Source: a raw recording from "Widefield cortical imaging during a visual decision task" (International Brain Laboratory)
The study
A collection of widefield calcium recordings from several mice and days. A head-fixed mouse turns a wheel to report which side a grating is on; correct choices are rewarded. The recordings allow activity across the dorsal cortex to be compared with stimulus, choice and outcome.

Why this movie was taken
It is one excerpt of many, not chosen for what it shows, and may be uneventful. Left panel: raw fluorescence under 470 nm light. Right panel: the same view as change from the excerpt's mean (mid-grey none, white +6%, black -6%), not corrected for blood flow, so brightness can mix calcium and blood signals. Contrast is fixed for the whole movie. 417 frames cover 0 to 40.0 s, about 0.1 s apart. Scale, orientation, mouse line and indicator are not given. Grating onsets (side, contrast; outcome): 0.5 s (right 25%; reward 4.1), 6.8 (left 0%; error 8.5), 12.1 (right 25%; reward 13.0), 15.7 (right 12.5%; reward 16.6), 19.3 (right 6.25%; reward 19.8), 22.4 (right 25%; reward 23.3), 26.0 (left 0%; error 26.8), 30.6 (left 25%; reward 30.8), 34.4 (left 12.5%; reward 34.7), 37.7 (right 100%; reward 38.5). At 0% no grating is visible.

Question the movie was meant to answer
Does cortical fluorescence change over the trials, where and when, and is any change related to grating, side or outcome?

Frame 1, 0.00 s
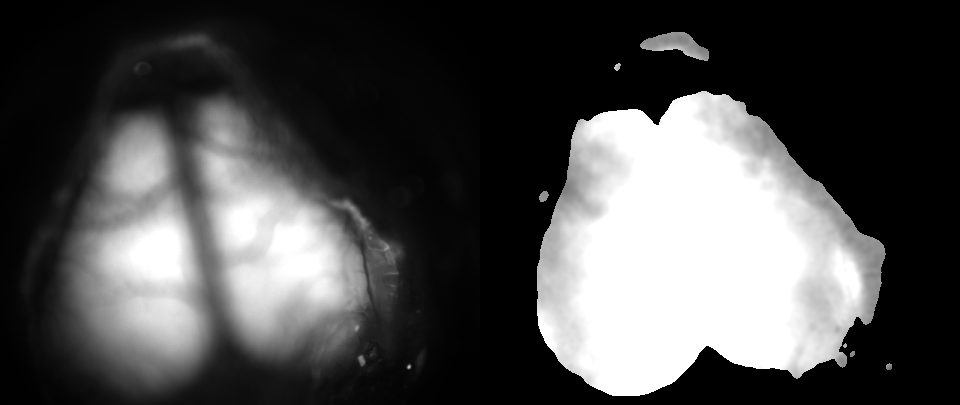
The dorsal cortex of an awake mouse fills the view: two hemispheres divided by the dark midline, where the superior sagittal sinus absorbs light, with branching surface vessels darkening the tissue. The narrow end is probably frontal and the broad end posterior, which would place motor areas toward the front, somatosensory areas laterally and visual and retrosplenial areas behind.

Blue light presumably excites a GCaMP-type indicator. When neurons fire, calcium enters and fluorescence rises, so each patch pools many cell bodies and the surrounding neuropil. Active cortex also draws in blood over the next second or so, and haemoglobin absorbs light, which can dim or reshape that signal. In mice, visual input drives mainly the opposite visual cortex, whereas movement, arousal and reward engage much wider networks. The trials can test which pattern follows grating, choice and outcome.

Half a second before the first grating, both hemispheres are already in a high-fluorescence state. Most medial and posterior cortex is at or beyond +6%, while lateral margins and anterolateral patches lie nearer the mean. This grating cannot be the cause. Movement, arousal or the preceding trial may have activated the cortex broadly, but blood volume or slow indicator bleaching could contribute, and saturation hides regional peaks.

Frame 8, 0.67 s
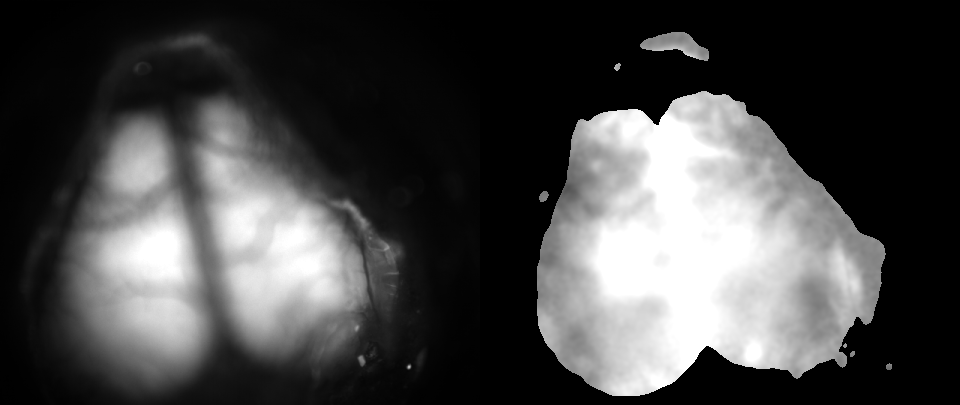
The cortex is swinging rapidly and bilaterally rather than holding a steady high state. Fluorescence falls by 0.19 s, is high again at 0.29–0.38 s, drops across both hemispheres by 0.48–0.58 s, then rebounds by 0.67 s, mainly along medial cortex. Bleaching and slow blood-volume changes cannot produce such reversals. Synchronous cortical firing, perhaps a roughly 3 Hz rhythm, is one candidate. The one-frame drop after 0.38 s is very fast for calcium indicator decay, though, so a quick change in absorption by blood may contribute. That drop is about 20% over the midline sinus but 5% in frontal cortex. Unstable illumination or sideways brain movement cannot explain it, because the non-cortical rim barely changes and the vessels keep their places.

At the trough, a compact mid-cortical patch in one hemisphere stays near +6%, possibly parietal or somatosensory cortex, so the fall is not uniform.

The rebound comes about 0.17 s after the right 25% grating, soon enough for a visual response. But it is broad and bilateral, and a similar rise preceded the grating, so a visual cause is not established.

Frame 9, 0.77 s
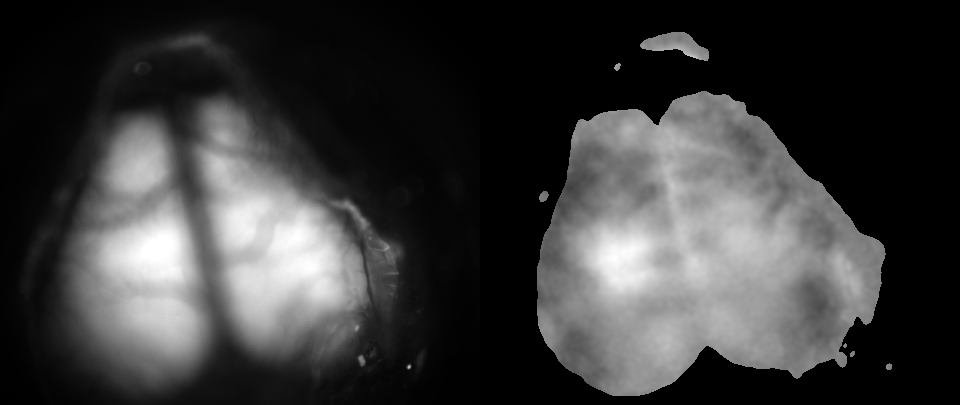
Most of the dorsal cortex loses its rebound within one 0.1 s frame, while one patch of mid-cortex stays near +6%. Medial and posterior areas of both hemispheres drop from saturation to only slightly above the mean, and anterolateral areas fall below it. This second one-frame collapse strengthens my doubt that the swings are purely neuronal: calcium unbinding from many indicators is slower. Slow blood inflow cannot do it either, and the steady rim and vessels again exclude a lighting change or sideways shift. The fall is steepest over the midline sinus (about 13%, against 2–5% in cortex), so a fast change in venous absorption is a good candidate for part of it. A fast indicator and synchronised firing could supply the rest.

The patch is a better candidate for local neuronal activity, because it stands out again once the shared signal falls and the matching area of the other hemisphere is only weakly raised. It probably reflects parietal or somatosensory processing, perhaps linked to limb or body movement. It was already visible around grating onset, and posterior visual cortex shows no comparable focal rise, so nothing yet ties it to the right grating.

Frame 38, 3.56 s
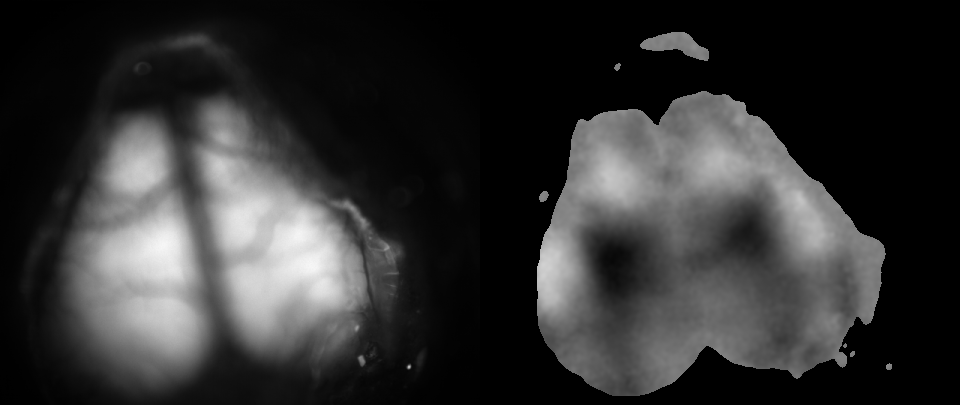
Mid-cortex in both hemispheres passes from one-sided activation into a deep, nearly symmetric trough before the reward at 4.1 s. The focal patch persists, enlarged and saturated, at 1.25 s, then fades by 1.73 s. A dip appears beside the midline, probably over retrosplenial cortex, at 2.12 s. By 3.08 s paired areas, probably limb or trunk somatosensory cortex, reach -6% or lower, the larger one at the former patch.

Blood inflow absorbing light could explain part of this, since the larger trough follows the patch's peak by nearly 2 s. The opposite trough follows only a weak rise, however, so reduced firing in both hemispheres, perhaps as limb movement paused, is equally plausible.

By 3.56 s the troughs are partly refilling while frontal and lateral cortex brighten on both sides. That could be motor and whisker or face areas engaging before a movement; it precedes reward delivery. Posterior visual cortex still shows no clear one-sided response to the right grating.

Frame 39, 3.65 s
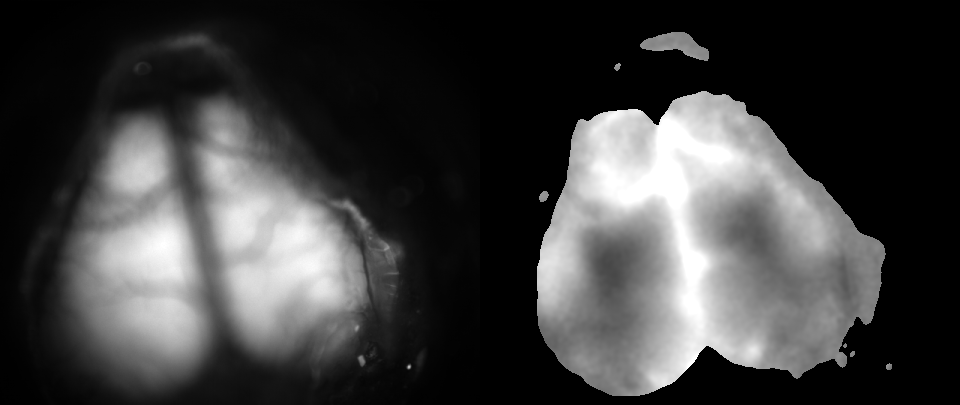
Medial cortex and the veins over it brighten together within one frame, on top of the slower regional pattern. In percentage terms the superior sagittal sinus (about +13%) and two frontal side branches dominate, but frontal and retrosplenial tissue also rises by about 5% and mid-cortex by 3%. The added light is similar over the anterior sinus and the tissue beside it, so that stretch of vein stands out mainly because it is dim; farther back the gain is locally larger beside the vein. Blood contains no neurons to report calcium, yet light from tissue around and beneath a vessel still reaches the camera (PMC7647397).

A sudden bilateral medial activation, less absorption by blood, or both would fit. In mice expressing calcium-insensitive GFP, apparent fluorescence also rises at locomotion onset (PMC12119086), so a movement could produce both together. A lighting change or sideways brain shift does not fit: the non-cortical rim changes by less than 1% and the vessels stay in place.

The paired mid-cortical troughs lighten but keep their places, so a shared rise lies over the regional pattern. The frontal brightening already present at 3.56 s remains a motor candidate. Reward, due at 4.1 s, cannot explain this jump.

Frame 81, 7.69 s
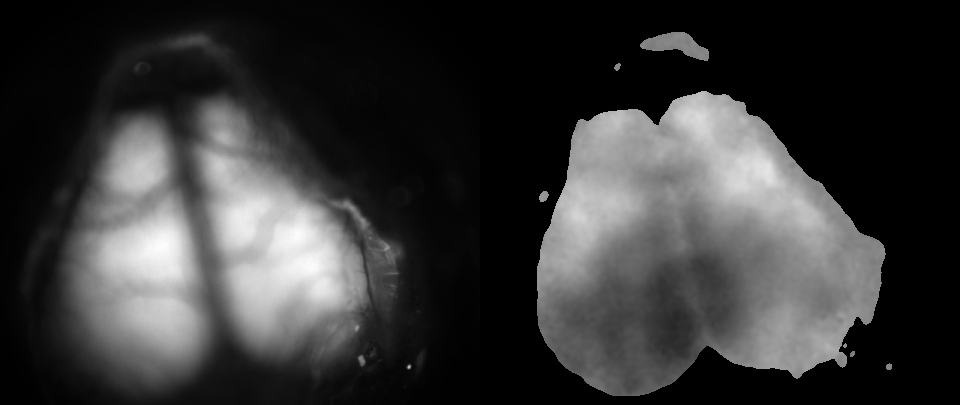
Around reward, frontal and medial cortex activate twice, then activity shifts laterally and gives way to a brief retrosplenial trough. A first medial surge peaks at 3.75 s and has largely decayed by 4.13 s. A second begins by 4.23 s, about 0.1 s after reward, and at 4.33 s frontal and midline-flanking cortex saturate. Reward delivery or licking could drive the second surge, but not the first. Anterolateral areas, probably orofacial or forelimb sensorimotor cortex, instead climb from 3.65 s, well before reward, and stay saturated at 5.00 s after the frontal poles have fallen. Wheel movement, followed by licking, would fit.

At 5.67 s paired retrosplenial areas reach about -5%. They were still near +1% at 5.38 s and are already recovering by 5.77 s, which is too brief for delayed blood inflow alone; reduced firing could contribute. Cortex is near its mean by 6.35–7.02 s.

At 7.69 s, 0.9 s into the 0% trial, retrosplenial and posterior cortex dim again while anterolateral cortex brightens modestly. No comparable medial peak is seen just beforehand, which argues against delayed inflow. With no visible grating, and before the error at 8.5 s, this is probably a movement or arousal state.

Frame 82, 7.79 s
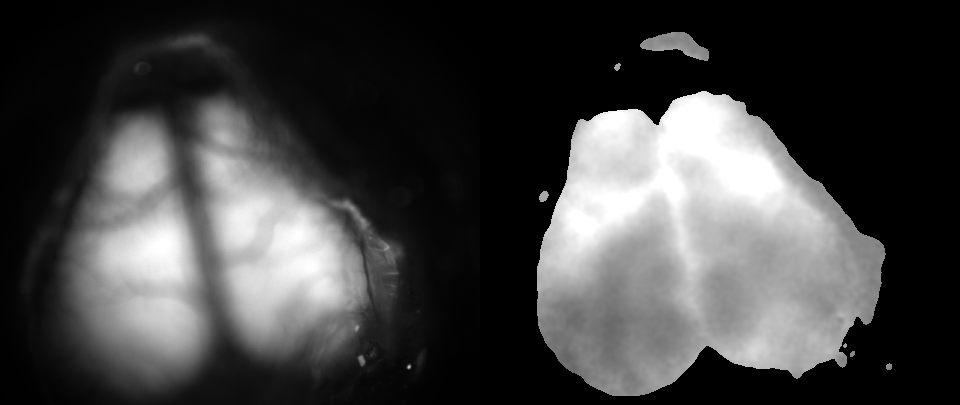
The cortex keeps its regional pattern while a bilateral jump is added within one frame. Anterolateral cortex, already modestly raised at 7.69 s, now saturates along with parts of the frontal poles. The retrosplenial and posterior trough fills to around the mean but remains the least bright region.

The sinus and at least one frontal side vein brighten again, as at 3.65 s, by about 8% against 2–5% in cortex. The added light is as large beside the vein as over it, and the non-cortical rim hardly changes, so this is neither stray light nor a signal confined to the vein. Calcium in medial cortex, a drop in absorption by blood, or both could produce it. Blood cannot be separated here, so the sudden filling of the trough is only weak evidence that retrosplenial neurons resumed firing. Anterolateral cortex is clearer: its saturation spreads beyond the veins and builds on an earlier rise, so sensorimotor activity probably contributes.

Both jumps precede the outcome, here by about 0.7 s before the error. Wheel turning or a postural strain could engage motor cortex and alter venous blood together, but two examples cannot establish this. No grating is visible in this trial, so a grating response is excluded.

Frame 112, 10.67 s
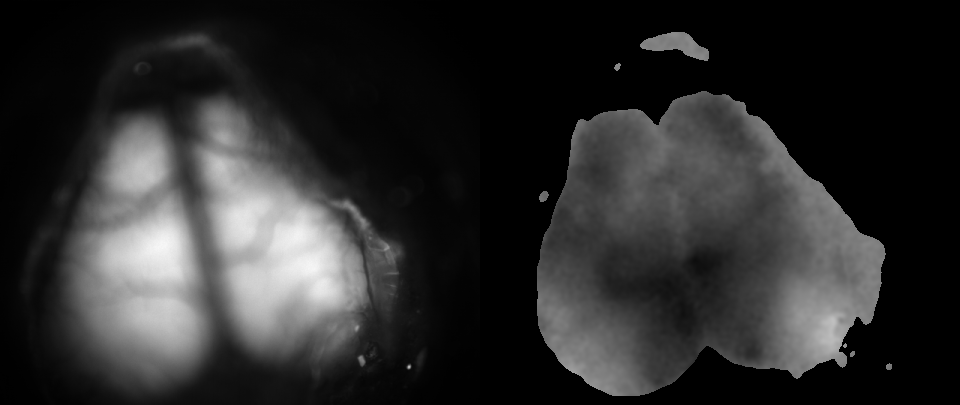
Around the error, medial and then anterolateral cortex repeat the sequence seen around reward, so that sequence is not specific to reward. Medial and frontal cortex surge to a peak at 7.9–8.0 s, about 0.5 s before the 8.5 s error, and a saturated midline band persists at 8.27 s. It is wider than the sinus and bulges where a curved side vein joins it. Frontal and medial cortex rise again by 8.65 s, just after the error, and anterolateral cortex joins. By 9.23 s medial cortex has fallen while anterolateral areas stay saturated on both sides. Choice, wheel movement or arousal probably starts this, with feedback perhaps extending it, since the reward at 4.1 s was likewise followed by a second medial rise. Reward consumption now looks less necessary as an explanation for the 5.00 s lateral phase, though licking remains possible.

Cortex nears its mean by 9.71 s. Retrosplenial cortex is still about +2% at 10.48 s, then drops to -5% by 10.67 s with adjoining mid-cortex. A 7% fall in 0.2 s is too abrupt for delayed arterial inflow; reduced firing or rapid venous filling is likelier. Posterolateral, probably visual, cortex stays modestly raised on both sides without any grating.

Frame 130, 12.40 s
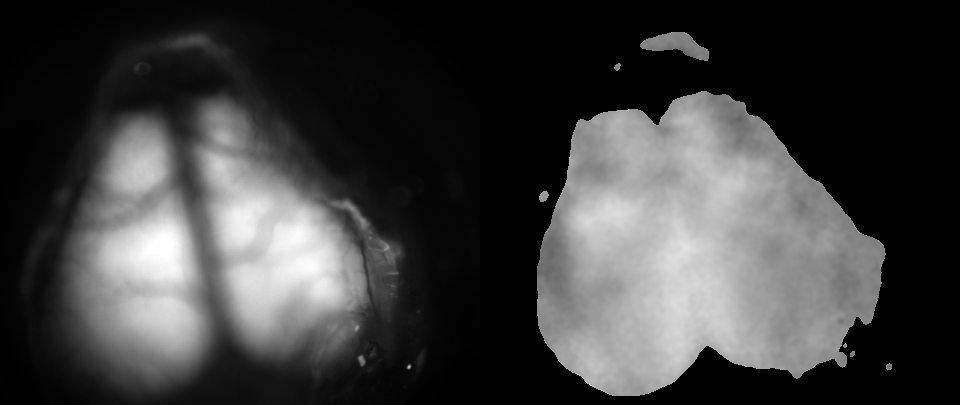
Sensorimotor and retrosplenial cortex move in opposite directions before the grating. By 10.96 s the retrosplenial trough has become a bilateral peak while anterolateral and mid-lateral areas dim; these reach -6% or lower at 11.25–11.54 s, more extensively in one hemisphere. Opposite signs rule out a single shared light offset. The retrosplenial reversal, within 0.3 s, is too fast for blood inflow alone.

The sensorimotor trough follows its 9.23 s peak by about 2 s, so blood may deepen it, but reduced firing during stillness is probable: the standard IBL task requires 400–700 ms of still wheel before each trial (PMC12408363).

Sensorimotor cortex refills partly by 12.02 s, before the 12.1 s grating. Then most of the dorsal cortex rises steeply on both sides from 12.21 s, about 0.1 s after onset, and by 12.40 s nearly all of it is raised, including a patch of mid-lateral cortex that is stronger in one hemisphere. In mice steering a wheel to visual stimuli, widespread bilateral activity likewise appears 150–200 ms after the stimulus when a movement follows (PMC8324299). The grating, any go tone, arousal or wheel movement could therefore contribute, but posterior visual cortex shows no clear focal, one-sided response. Reward is still 0.6 s away, so it cannot be the cause.

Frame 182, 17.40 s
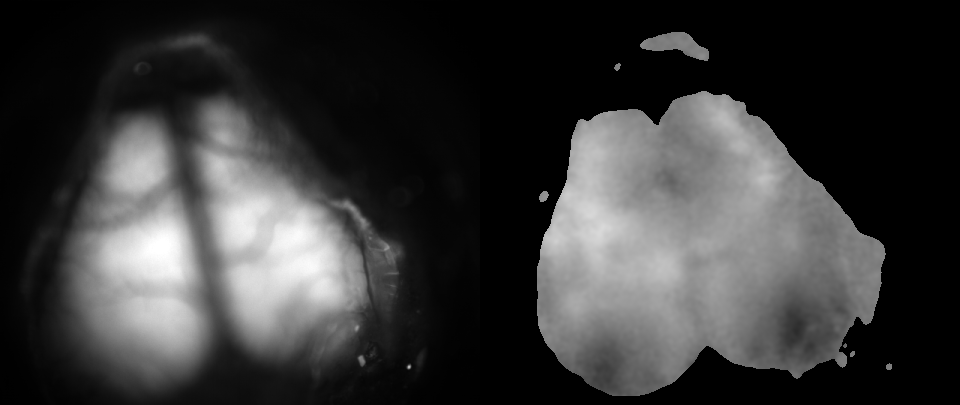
Sensorimotor cortex runs through two activations separated by a pre-grating quiet phase. Between 12.6 and 13.08 s one hemisphere's sensorimotor patch reaches about +10% while its counterpart stays near +4–5%. The counterpart catches up at 13.17–13.27 s, 0.2–0.3 s after reward, when anterolateral cortex saturates on both sides and the sinus brightens too. Wheel turning could explain the one-sided lead, and licking the bilateral phase. By 14.04–14.90 s most cortex falls below its mean, with frontal and sensorimotor areas lowest at 14.90 s. Reduced firing during stillness fits, perhaps deepened by blood.

At 15.77 s, paired sensorimotor troughs persist while posterior, probably visual, cortex is raised on both sides, more in one hemisphere. This is only 0.07 s after the right 12.5% grating, and both the rise and its asymmetry were present at 15.67 s, so arousal or anticipation is more likely than an evoked response.

By 16.06 s, 0.36 s after the grating, nearly all cortex has risen, including anterolateral areas on both sides, well before the 16.6 s reward. By 16.54 s anterolateral activity is stronger in one hemisphere, which suits wheel turning. At 17.40 s it is only modestly raised, while paired posterolateral areas dim; delayed blood inflow or reduced firing could explain that.

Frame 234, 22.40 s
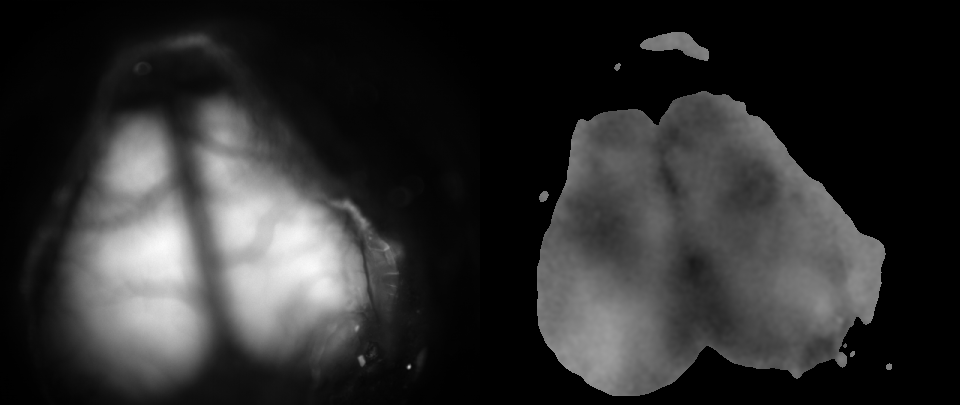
Sensorimotor cortex again falls quiet before both gratings, with a brief surge between. By 18.27 s, anterolateral cortex has dropped on both sides, narrowing by 19.04 s to paired troughs that precede the 19.3 s grating. Similar but shallower troughs return by 22.40 s, right at the next onset. This recurrence supports reduced firing while the mouse holds the wheel still, although blood may deepen it.

Sensorimotor cortex starts to recover by 19.62 s, before the 19.8 s reward, and more in one hemisphere, as wheel turning would predict. At 19.90 s, 0.1 s after reward, the sinus and its frontal tributaries saturate while frontal and sensorimotor tissue is also raised, by about 4–6%. Less absorption by blood probably adds to a real cortical rise here. The sinus and the junction beside it are dark at 20.77 s, while tissue nearby is closer to its mean, which suits more venous blood about a second after the activation.

At 22.40 s one hemisphere's posterior, probably visual, cortex is slightly above its mean while the other's is below, and retrosplenial cortex dims. This coincides with grating onset, too early for an evoked response, so anticipation or arousal is likelier.

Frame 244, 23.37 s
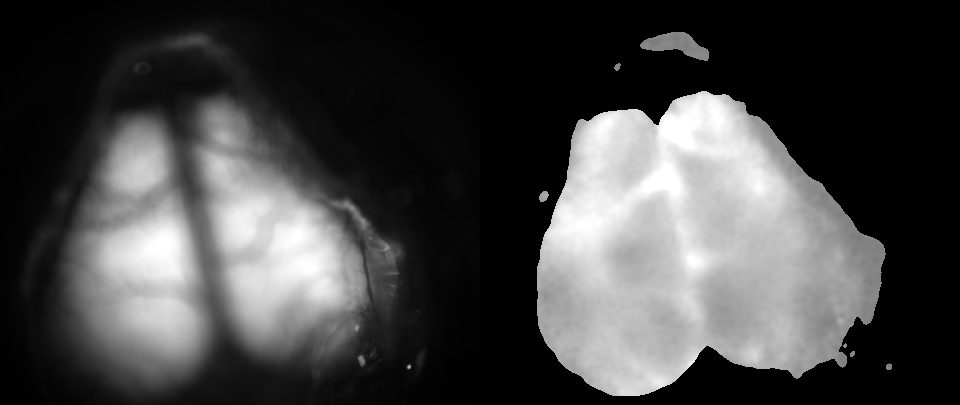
Sensorimotor cortex comes out of its pre-grating quiet in two steps, with a faster fluctuation along the midline. Its paired troughs lighten from 22.40 to 22.69 s. Frontal cortex then climbs to about +4% by 22.98 s, 0.6 s after the grating, falls back to its mean at 23.17 s and jumps again by 23.37 s, when anterolateral cortex is strongly raised on both sides; one mid-cortical patch stays lower than its surroundings. Wheel movement or arousal probably drives much of this. The first step precedes the 23.3 s reward, and reward came only 0.07 s before the second is seen.

Posterior midline cortex, probably retrosplenial, darkens to -6% beside the sinus at 22.60 s, largely refills by 22.79 s, darkens again at 23.17 s and is bright at 23.37 s. The sinus and its tributaries also flip from dark to bright. Refilling this fast is not blood inflow. Because the rim and vessel positions stay steady, lighting and sideways brain movement are excluded, leaving rapid changes in venous absorption and in retrosplenial firing, which these data cannot separate.

Posterior visual cortex, already slightly higher in one hemisphere at onset, shows no distinct new response to the grating.

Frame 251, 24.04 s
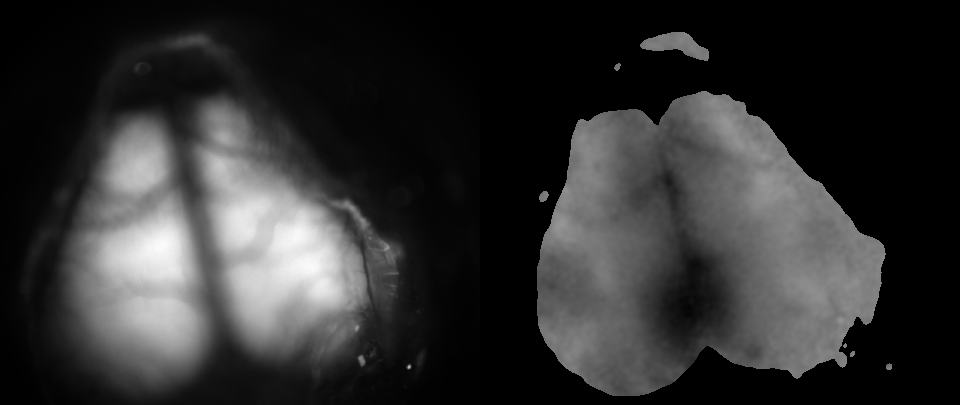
Sensorimotor cortex winds down after reward while retrosplenial cortex sinks, with the midline fluctuation over both. The sinus and the venous junction beside it saturate at 23.46 s, shrink at 23.56 s, widen again at 23.65 s and are dark by 23.85 s. Such reversals are too fast for arterial inflow, and the steady rim excludes changing light. Venous blood shifting with licking or breathing, mixed with light from the medial tissue around the vein, is a possible source.

Two regional changes look more neuronal. A compact anterolateral patch in one hemisphere stays bright at 23.75–23.85 s as its surroundings fall, then fades by 24.04 s, like decaying calcium after local firing, possibly forelimb or orofacial. Posterior tissue on both sides of the sinus already dims at 23.65 s while the sinus is still saturated, is darkest as a pair of flanking areas at 23.75 s, and after a brief lightening at 23.94 s becomes a trough of about -5%, wider than the vein, by 24.04 s. Its separate timing from the vein supports a tissue contribution, although the brief lightening shows that the fluctuation still affects its depth.

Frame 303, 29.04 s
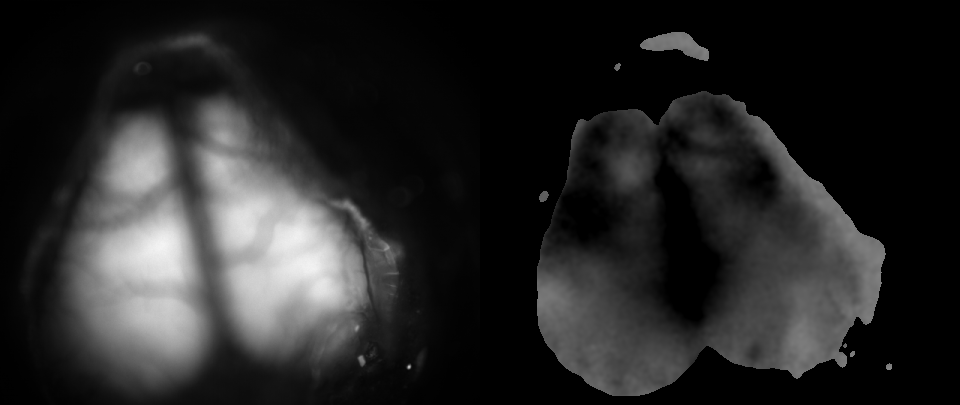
Sensorimotor cortex quiets before the 0% trial, re-engages briefly, then sinks into a deeper, longer trough after the error. Retrosplenial cortex first recovers: a bilateral surge at 24.3–24.7 s lifts it to about +3%, with mid-cortex raised and the sinus briefly bright. It then sinks again, as paired spots flanking the sinus at 24.90 s that reach -8% or lower at 25.10 s while the vein is only about 2% below its mean, which supports a tissue contribution. The spots fade and return within half a second, too fast for arterial inflow. Paired sensorimotor troughs appear before the 26.0 s onset, again consistent with holding still.

At 26.54 s most cortex is modestly raised, more in one hemisphere's lateral areas, probably with wheel movement or arousal since no grating is visible. After the 26.8 s error, the midline saturates dark by 27.40 s, and by 28.17 s frontal and anterolateral cortex are at or below -6% on both sides, only partly recovering by 29.04 s. Posterolateral cortex is less affected. Reduced firing during stillness is plausible, with added venous or cortical blood deepening it; the midline band covers the sinus and a venous junction.

At the first error these areas were strongly active 0.3–0.7 s afterwards; here they are not at 0.6 s, so error alone does not fix the response.

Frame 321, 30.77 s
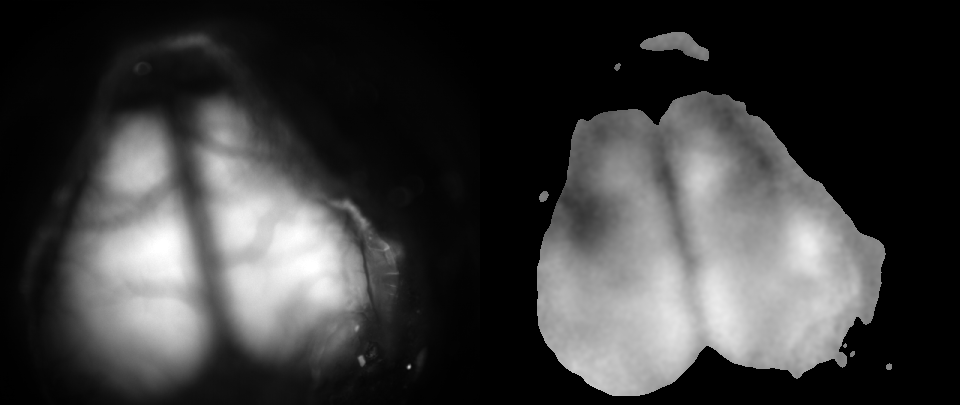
Sensorimotor cortex stays quiet until the left 25% grating at 30.6 s, then joins a fast, bilateral rise. Its paired troughs persist through 30.48 s, again consistent with the mouse holding still, while posterior and posterolateral cortex recovers. Tissue beside the sinus refills, darkens at 29.62 s and refills again by 30.19 s, leaving mainly the vein and its junction dark; so a fast midline fluctuation probably exaggerated the 29.04 s trough.

By 30.77 s nearly all cortex is raised, including retrosplenial strips flanking the sinus and a compact lateral patch in one hemisphere near +5%. The sinus lightens but stays darker than its flanks, unlike the earlier surges, so tissue activity probably contributes more here. The other hemisphere's sensorimotor trough has only partly filled.

Reward at 30.8 s is too late, but so prompt a choice means wheel turning was probably under way. The patch, perhaps whisker somatosensory or lateral visual cortex, would suit a response to the left grating if it lies opposite that side. But it has been climbing since about 29.4 s, already reaches +3% at 30.58 s, and shows no clear change of slope at onset, so it is weak evidence for one.

